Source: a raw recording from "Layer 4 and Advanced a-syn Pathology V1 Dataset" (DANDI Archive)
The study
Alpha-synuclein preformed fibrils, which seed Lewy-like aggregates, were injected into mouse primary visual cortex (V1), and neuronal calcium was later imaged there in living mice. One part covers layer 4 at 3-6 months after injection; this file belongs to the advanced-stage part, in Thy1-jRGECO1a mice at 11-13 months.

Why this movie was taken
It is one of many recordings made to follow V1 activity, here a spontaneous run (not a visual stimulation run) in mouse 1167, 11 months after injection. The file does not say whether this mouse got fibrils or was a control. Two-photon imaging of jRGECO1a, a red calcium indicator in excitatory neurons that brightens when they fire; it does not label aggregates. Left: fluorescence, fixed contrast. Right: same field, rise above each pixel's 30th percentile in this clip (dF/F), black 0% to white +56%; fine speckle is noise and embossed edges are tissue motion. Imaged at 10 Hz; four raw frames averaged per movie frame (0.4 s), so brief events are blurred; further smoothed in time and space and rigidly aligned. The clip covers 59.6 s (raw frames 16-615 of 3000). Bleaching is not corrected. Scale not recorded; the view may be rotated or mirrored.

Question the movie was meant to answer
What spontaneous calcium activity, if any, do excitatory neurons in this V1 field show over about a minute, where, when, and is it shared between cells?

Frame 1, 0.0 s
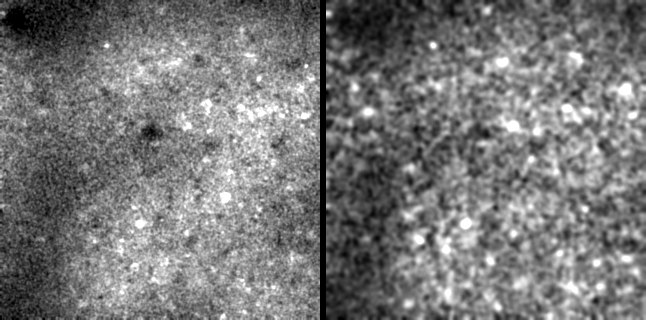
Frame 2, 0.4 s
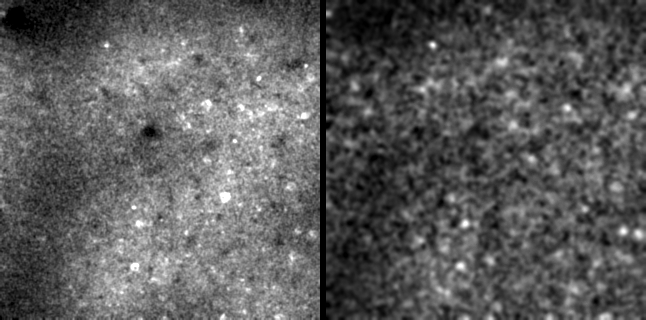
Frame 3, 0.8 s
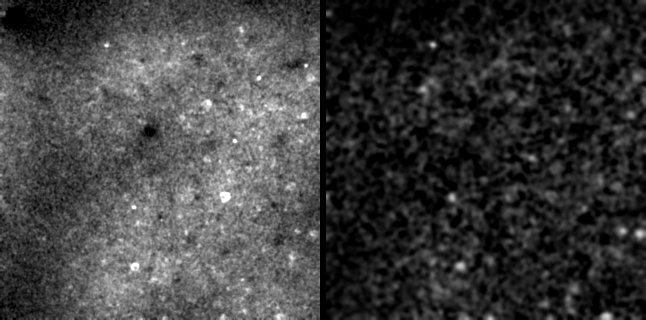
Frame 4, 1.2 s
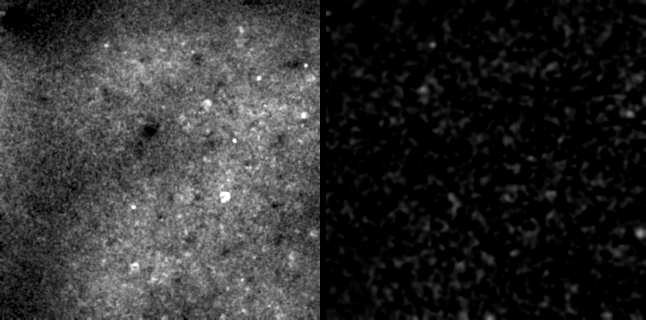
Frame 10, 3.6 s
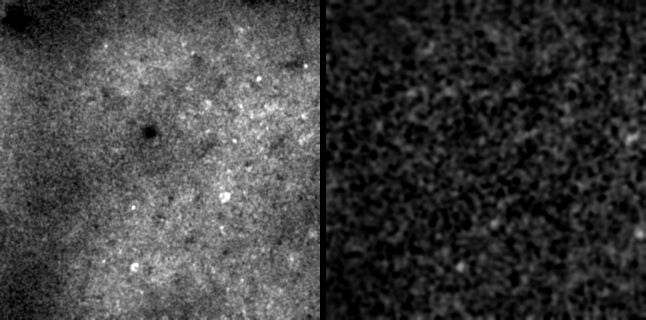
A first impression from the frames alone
The two strongest population states seem to re-engage the same subset of sites. Seen: the lower soma that is intense at 44.4-45.6 s appears to occupy the same place as the soma that stays raised at 0.0-0.4 s. An upper punctate site stands out at 0.0-0.8 s and again at 44.4-48.0 s, and at least two central or lateral sites match between 0.0 and 45.6 s. The upper member of the central pair outlasts much of the field at both endings (0.8 s and 47.6-48.0 s). These sites are not conspicuous in the sampled weaker rises, such as 13.6 and 20.4 s. The notes treat the two states separately and do not report this overlap. Inference: strong states may recruit a preferred ensemble with a preferred drop-out order. Alternatively, sites with more responsive indicator or less background may simply show larger dF/F whenever shared input is strong.

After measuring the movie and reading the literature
Strongest activity surges partly reuse the same sites
In one minute of spontaneous activity in one mouse's visual cortex, the two largest field-wide surges, about 44 s apart, shared some of the same bright spots (16 of the first surge's 45, about 6 expected by chance), and a minority of the shared spots also lit up in strong surges of a separate visual-stimulation recording.

What cannot be decided comes first. A test over many strong events, behaviour and axial focus are all missing, and the claimed drop-out order came out not significant (rho 0.19-0.37, p 0.085-0.15).

In this field of one aged mouse's visual cortex, activity surges twice in the minute far above its usual rises: once already fading as the clip opens, and once at 44-48 s. The surges share sites. Of 45 sites active in the first, 16 are active in the second, where about 6 are expected by chance; 29 are not. The maps correlate at 0.21 against a shifted null of 0.00±0.02, while the second surge's own halves agree at only 0.31. No frame outside the two surges resembles the opposite one.

Of the reader's sites, the lower soma recurs and is quiet otherwise. The upper punctate site and the upper member of the pair recur but also rise in weaker events; the lower member does not recur. As a group, shared sites also rise on average in several weaker events. So 'strong surges only' is too strong.

Processing does not create the overlap: it persists with separate baselines (0.25), multiplicative scaling (0.21) and saturating pixels removed (0.18). Excerpting, however, leaves one full-amplitude frame of the first surge.

Brightness matters. Overlap is 0.40 in the brightest tenth of pixels and 0.14-0.17 elsewhere. Controlling for brightness, variability and weak-event gain leaves 0.14. Against matched sites the 20 strongest first-surge sites stand out, but the 40 strongest barely do (p=0.04). Tissue shift within the plane is ordinary; vessel contrast is above usual, so a focus change is not excluded.

The grating run of the same field gives partial support. All three strong windows resemble the second surge (0.11-0.21) and, weakly, the first (0.045-0.09); weak rises do not. But those strong periods barely resemble each other (0.04), and only 3, 7 and 5 of 17 shared sites are active in them. A second field of the same mouse showed no recurrence, and three other mice's clips could not test it.

The best reading is graded participation: some sites join more reliably whenever the field is strongly driven. Arousal or movement is a guess. Recurring V1 ensembles with partial membership are published (PMC8376248), as is population coupling similar in spontaneous and driven activity (PMC13171287). What is left as new is only this instance, and nothing ties it to fibrils, since treatment is unknown.

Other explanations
(1) Brighter or more responsive indicator at some sites: r 0.40 in the brightest tenth, 0.14-0.17 elsewhere, unchanged when scaled multiplicatively. Simple proportional gain predicts resemblance in weak rises, which is missing (-0.02 to -0.04), but threshold-like gain or low weak-event signal would fit. The decisive gain-matched, event-shuffled test over many strong events cannot be run on two events. Probability 0.25 as main cause.

(2) Axial tissue displacement in strong states: no excess in-plane shift (0.05-0.29, overall median 0.21 px) and staggered site peaks (44.0-48.4 s), structural proxy 0.00 and -0.06. Against my reading: vessel contrast is above usual in surges (0.52-0.58 vs 0.509±0.016), which brighter neuropil or a focus shift could both give. No z-stack, so not excluded. 0.12.

(3) Discrete preferred ensemble with fixed drop-out order: 29 of 45 sites unshared, order not significant. 0.05.

(4) Chance: excluded for the map overlap, not for drop-out order.

(5) Shared neuropil or scattered light alone: local background removed, compact sites remain. 0.03.

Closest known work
Nearest: PMC8376248 (Pérez-Ortega, eLife 2021; opened, passages read). Same: two-photon mouse V1, spontaneous and grating runs, ensembles recurring with partial membership, locomotion correlation examined. Differs: GCaMP6 mice, extracted cells, many events. Left as new: only the instance in an aged mouse from a fibril study, with two surges.

PMC13171287 (eNeuro 2026; opened): strong 'choristers' and weak 'soloists', coupling strength correlated between spontaneous and stimulus-driven activity. Differs: macaque electrophysiology. It cites Okun 2015, not opened.

PMC8643497 (Brain Commun 2021; opened): fibril-seeded mice, somatosensory cortex, raised spontaneous activity and whisking-linked pairwise correlation. The passages read did not cover recurrence of sites between surges.

PMC5030095 (eLife 2016; opened): 28% (dark) and 47% (gratings) of V1 excitatory cells respond to locomotion. The passages read did not cover event-to-event recurrence.

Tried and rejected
The display dF/F panel was not used for overlap (saturation, dim-pixel damping); maps were rebuilt from the linearised left panel with local background removed. PROCESSING: averaging four raw frames and 1-2-1 smoothing cannot link surges 44 s apart, but does smear event 1's drop-out. A shared baseline could correlate maps: with separate baselines r is 0.25 additive, 0.21 multiplicative. Saturation: 0.9% of tissue pixels in frame 1, 0.3% in event 2; excluding saturating pixels r is 0.18. Excerpting did matter: the clip starts after event 1's peak and holds only two strong surges. Single-plane imaging leaves axial motion open. Brightness, skew, variability and weak-event gain were insufficient. Drop-out order was not established. NOT RUN because impossible here: event-shuffled test over all 3000 raw frames, alignment to running or pupil, z-stack. One script failed on formatting and was rerun as a check.

